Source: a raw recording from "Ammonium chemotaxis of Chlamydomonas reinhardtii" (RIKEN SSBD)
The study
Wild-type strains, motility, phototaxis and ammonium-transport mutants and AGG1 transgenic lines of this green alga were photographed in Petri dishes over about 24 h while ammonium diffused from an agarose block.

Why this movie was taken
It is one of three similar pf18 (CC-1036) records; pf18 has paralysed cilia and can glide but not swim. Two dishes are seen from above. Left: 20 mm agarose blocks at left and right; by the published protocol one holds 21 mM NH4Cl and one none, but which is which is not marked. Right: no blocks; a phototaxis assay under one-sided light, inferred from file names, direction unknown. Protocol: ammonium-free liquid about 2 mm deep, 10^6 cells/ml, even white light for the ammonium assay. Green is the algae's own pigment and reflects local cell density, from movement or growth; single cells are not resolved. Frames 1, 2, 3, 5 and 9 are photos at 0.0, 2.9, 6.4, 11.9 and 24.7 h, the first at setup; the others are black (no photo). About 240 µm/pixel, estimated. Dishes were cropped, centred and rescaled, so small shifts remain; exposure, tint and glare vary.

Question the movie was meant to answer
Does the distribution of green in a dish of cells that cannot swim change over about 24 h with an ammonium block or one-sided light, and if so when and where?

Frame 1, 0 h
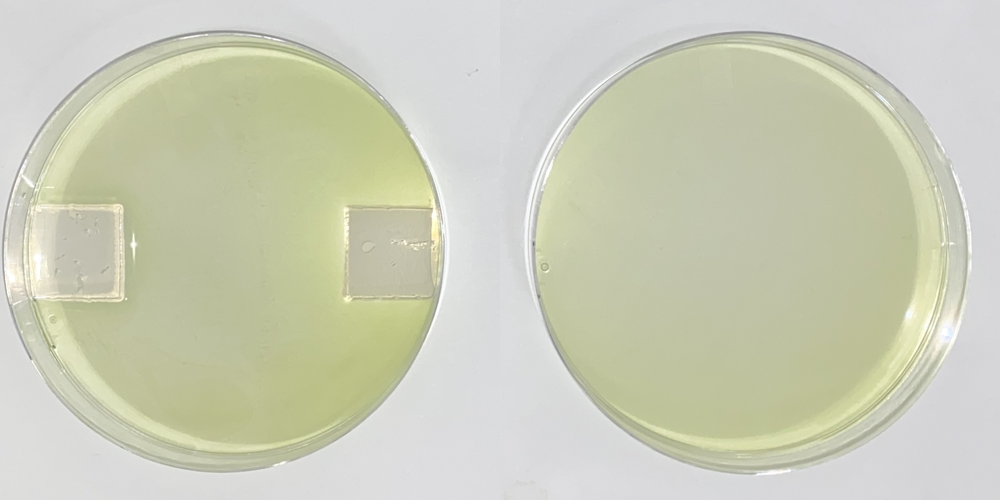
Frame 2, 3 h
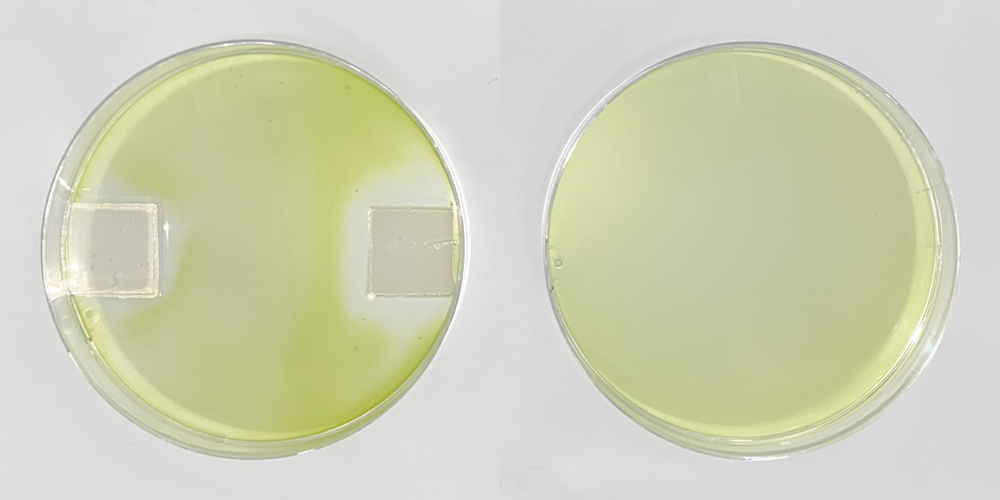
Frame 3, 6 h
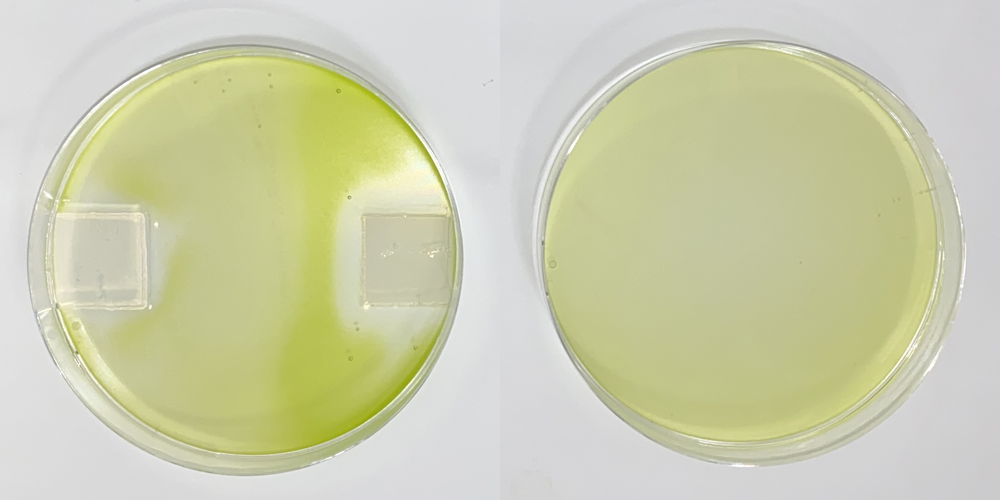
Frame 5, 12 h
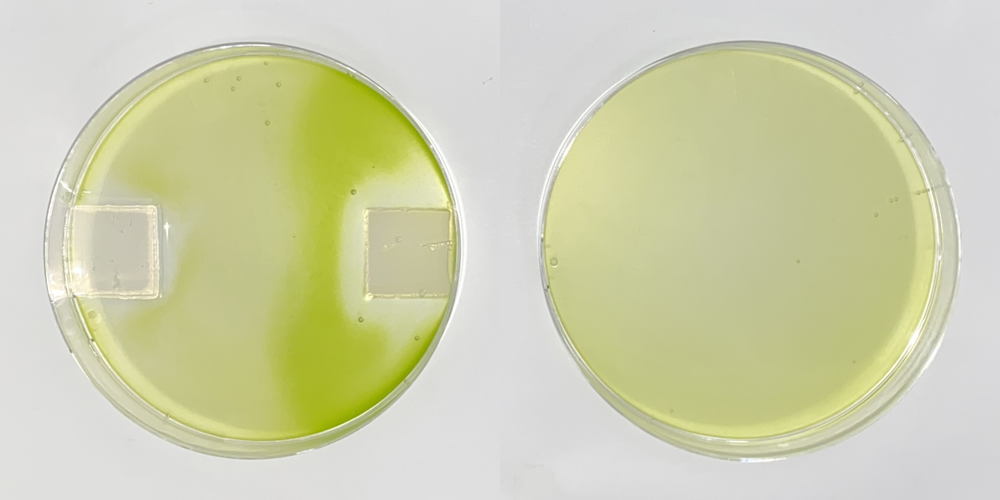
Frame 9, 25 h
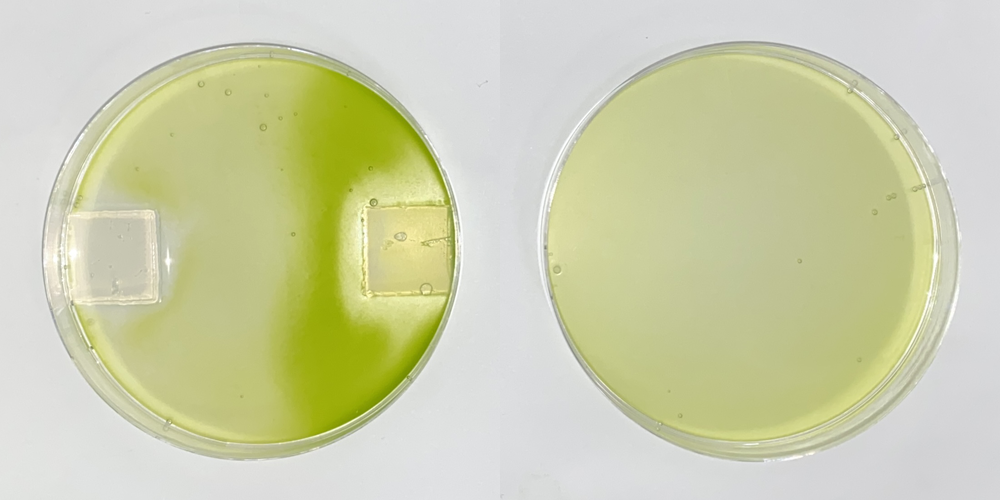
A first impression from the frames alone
The band keeps the early boundaries for about 22 h while deepening, like a flow pattern later developed by growth or greening. Seen: the band is in place at 3 h, its inner margin stays about 6 mm from the agarose, and its outer edge advances only about 2 mm while pigment deepens to 25 h. No matching loss appears at the centre or left. Inference: early transport would set where cells lie, and later nitrogen-fed chlorophyll synthesis or division would intensify that pattern. An end-point photo could then be read as chemotaxis in a strain that never moved toward ammonium. Photo saturation hides the true late gain.

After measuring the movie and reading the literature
Green band deepens in place without visible donor
In one dish of algae that cannot swim, a faint green band near the right-hand block at 3 hours became much greener over the next day while the rest of the dish lost almost none of its green, which fits growth or new pigment in place better than long-range migration, although cells and ammonium were not measured.

Not tested first: no cell counts, chlorophyll per cell, ammonium or flow were measured, and the ammonium block is unmarked. Cause is therefore inference.

Pf18 cannot swim, so a green band beside one block asks whether cells moved there or pigment was made there. After registration on the block corners, the band's outer foot in the main dish shifts -1.4 to +4.3 mm between 3 and 25 h on 4 of 5 rows, and its inner margin stays 6-7 mm from the block. On the fifth row the outer foot appears only by 6 h. Relative to the block-free dish, band signal rises from 1.99 to at least 5.05, while centre (1.40 to 1.41) and left (1.34 to 1.39) hardly change.

A pigment budget separates two phases. In 0-3 h, right-half gains and losses nearly cancel in 3 of 3 dishes measured (+0.7%, -3.0%, +0.1%), as local displacement would give, although left halves fell, by 5% in main. From 3 to 12 h the main dish gains 66% on the right and loses 0.5% on the left. Long-range migration needs a donor and none large enough is seen. Pf14 11/22 is less clean: its left loss is about 18% of its right gain over that interval. Later gain is similar where early signal fell, stayed or rose, but rank correlations are inconsistent (-0.23, +0.45, +0.17), so independence is only approximate. The paper's 14.3 h doubling time is ample for the measured rise.

The interpretation needs correcting. The 3 h band is barely stronger than the gradient already present at setup; most contrast develops after 6 h. Early displacement explains the haloes and inner margin, but the outer edge may mark ammonium reach. Flow is inferred from haloes and cold-stored blocks. And stable outlines hide a changing active zone: after 12 h, gain starts 5.5-10 mm closer to the block than before. That retreat occurs in 2 of 3 dishes that can be judged; pf14 11/22 expands instead.

All five dishes end greener on the right, but the fixed outer boundary is clear only in the main dish: it fails in two others and cannot be judged in two. Photos are single exposures; colour processing and clipping could alter the size of the late gain but not easily a flat reference beside a rising band.

The source paper already calls pf18 defective, reports division and sets an index cutoff of 2. My approximate index passes it in 1 of 5 dishes, barely, and not in this one, so misreading as chemotaxis is largely guarded against. What remains new is the timing, the budget and the retreating gain zone.

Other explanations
Long-range migration, for example gliding (about 5%). Against: centre and left barely change after 3 h in main; the authors call pf18 defective in ammonium chemotaxis. For, weakly: left losses in 0-3 h (3 of 3 dishes) and in pf14 11/22 at 3-12 h (about 18% of its right-half gain). Exact replacement of lost pigment is not excluded.
Outer edge set by ammonium reach rather than early cell transport (about 50%, a variant of phase 2). For: lower row of main has no clear early pile-up at its later edge; pf14 11/22 greens where there was no early band. Against: early and later edges coincide on 4 of 5 rows in main.
Pigment per cell only, or division only: cannot tell.
Photographic artefact (under 5% for the deepening). Exposure, tint, phone colour processing and blue clipping could distort its size; each frame is one photo with no averaging or projection, but empty slots mean only five times are sampled. Registration jitter moves edges 2-4 px in main (up to 16 px on one row of pf18 11/19). The 6-12 h gain is about 60 SD of a smoothed centre profile, not of replicate dishes.
Settling or optical change: right-dish B-G rises 1.8-fold by 6 h then stays flat; normalisation removes what is shared, not a local difference.

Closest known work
Nearest: PMC10319813 (opened): same dataset and assay; pf18 negative, pf14 index below 2, doubling time. Left as new: where and when a non-swimmer's green develops, the pigment budget, and the retreat of the gaining zone.
PMC11621555 (opened, passages): pf18 reduced in an ammonium lane assay with density profiles over 24 h; no two-phase pattern in the passages read.
PMC11962504 (opened, passages): nonmotile Chlamydomonas displaced by bacteria-driven flow; different driver.
PMC4632702 (not opened, search opening only): Chlorella regreening after nitrogen resupply over 3-5 days; no spatial pattern stated.
PMC12919227 (not opened, search opening only): model of nonmotile cells consuming a diffusing nutrient, spread slowed by depletion; conceptually close.

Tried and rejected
Single-channel red density (glare near the right block gave false falls); template matching for registration (unreliable; replaced by hand-read corners, less precise in pf14); half-maximum edges alone (pulled inward by deepening and clipping); early pile-up as predictor of later gain (sign differs between dishes). Searches on convection artefacts, nitrogen-refed greening and immotile accumulation found no report of this pattern; limited to open papers' titles and abstracts.

